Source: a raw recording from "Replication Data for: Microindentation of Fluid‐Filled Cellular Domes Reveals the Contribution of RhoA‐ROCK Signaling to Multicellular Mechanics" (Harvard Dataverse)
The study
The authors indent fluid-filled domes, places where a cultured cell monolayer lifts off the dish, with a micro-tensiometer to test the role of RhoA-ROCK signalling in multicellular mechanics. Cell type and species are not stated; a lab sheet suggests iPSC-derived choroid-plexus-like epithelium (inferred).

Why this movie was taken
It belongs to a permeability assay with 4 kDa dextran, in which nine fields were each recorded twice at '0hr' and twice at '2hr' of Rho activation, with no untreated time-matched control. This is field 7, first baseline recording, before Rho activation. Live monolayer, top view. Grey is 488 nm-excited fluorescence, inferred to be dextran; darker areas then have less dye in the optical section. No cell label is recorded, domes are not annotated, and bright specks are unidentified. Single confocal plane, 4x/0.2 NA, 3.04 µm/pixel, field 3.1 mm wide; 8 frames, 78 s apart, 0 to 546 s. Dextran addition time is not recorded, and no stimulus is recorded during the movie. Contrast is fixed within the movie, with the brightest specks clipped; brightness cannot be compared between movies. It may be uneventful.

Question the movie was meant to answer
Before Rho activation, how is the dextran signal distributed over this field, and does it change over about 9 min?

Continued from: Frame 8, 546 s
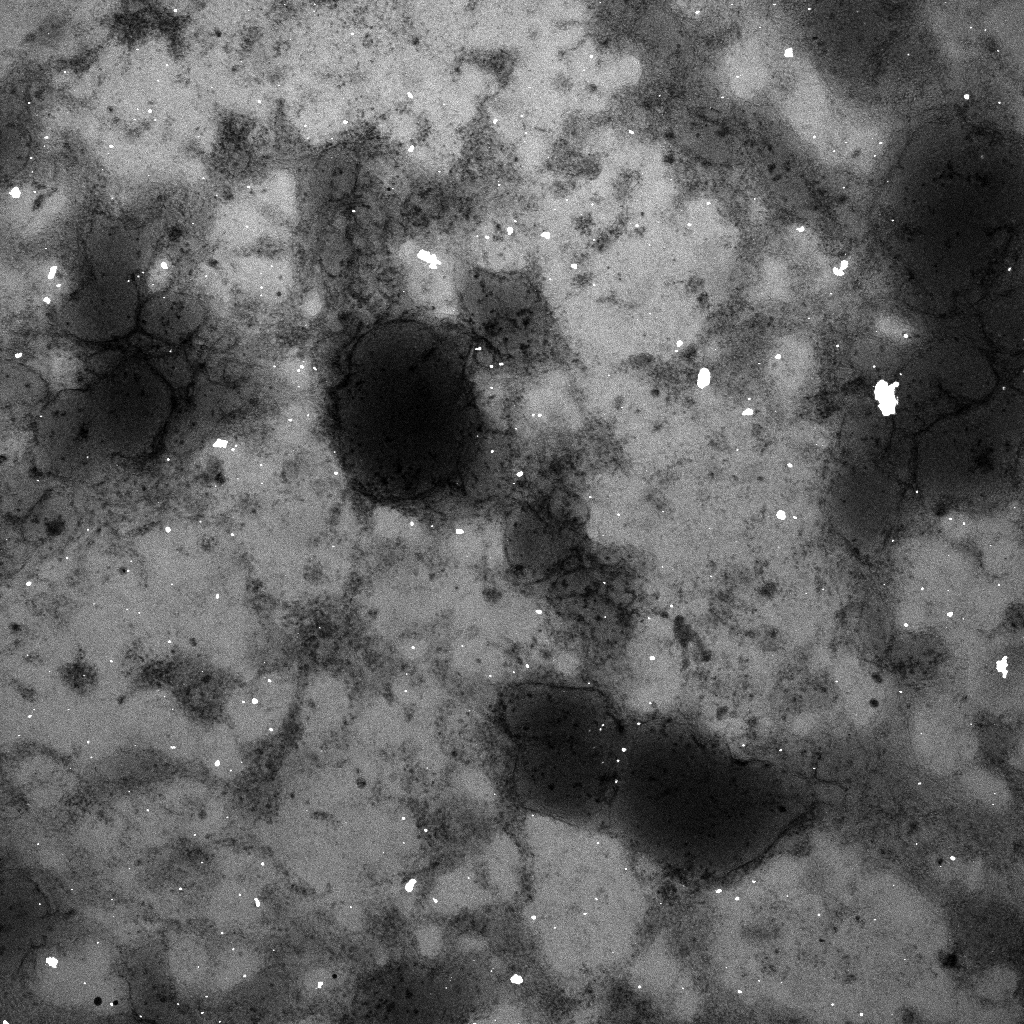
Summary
The epithelial sheet separates fluids by sealing tight junctions between its cells. In fluid-transporting epithelia generally, ion pumping draws water beneath the sheet and can raise domes, while RhoA-ROCK contraction can strain the seal. Here, before Rho activation, the sheet already holds an uneven dextran pattern at 0 s: broad dye-rich areas surround rounded dye-poor territories with thin, branching rims. These are probably domes excluding dye, though thick cell mounds remain possible.

Through 546 s the territories show no visible filling, collapse or swelling, and the edge of the best-defined one does not move measurably. Free dextran of this size (diffusion about 130 to 150 µm²/s in water [PMC3821608]) would spread about 380 µm in that time, so a barrier or displacing cells must maintain the contrast. Meanwhile the fluid carries loose material unevenly. The largest cluster moves 3 to 4 µm/s in the first interval, slows near a dye-poor edge by 390 s, then moves over the rims by 468 s and partly back by 546 s, leaving the uncovered rims intact. This motion does not report transport through cells.

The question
The dextran signal is strongly patchy: broad dye-rich areas, mottled zones probably occupied by cells, and several dye-poor territories, the best-defined about 0.5 by 0.6 mm. That pattern does not change over about 9 min; only loose particles move. The absolute signal does creep up, by about 4 to 5% in dye-rich areas and about 2 grey levels in dye-poor ones. The neighbouring field 8 shows the same stepwise rise, so it has a shared cause, such as illumination, focus or dye in the medium, and it is not evidence of dextran entering these territories. It also sets the limit: a leak that adds less than a couple of grey levels would be hidden. The movie therefore answers the descriptive question clearly. It answers only partly what the pattern says about permeability: dye addition time and sheet height are unknown, so stability could mean tight junctions, slow leakage or a balance already reached. It cannot test Rho's effect.

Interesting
1. The dye-poor rims form branching networks that persist at every time. They could be folds or contractile cell ridges anchoring neighbouring domes. The lines are certain and their identity is a guess. Z-stacks with membrane, F-actin and ZO-1 labels would test it.

2. The dye-poor territories differ in darkness, and some grade from a darker interior to a lighter margin. This could reflect dome height, or different amounts of leaked dye. I am confident of the gradient but unsure of the cause. Z-stacks with a second tracer beneath the sheet, or local bleaching and recovery, could separate these.

3. Some specks hold still throughout, including one beside the small dye-rich patch and two on the border between the adjoining territories. A larger speck on that same border does not: it slips about 40 µm between 156 and 234 s and is back near its start by 546 s. The fixed ones are probably attached to cells or lodged in furrows, while the wanderer is loose and is either resting on the sheet or carried just above it. Gentle washing, plus viability and membrane stains, would distinguish bound debris, dead cells and dye aggregates.

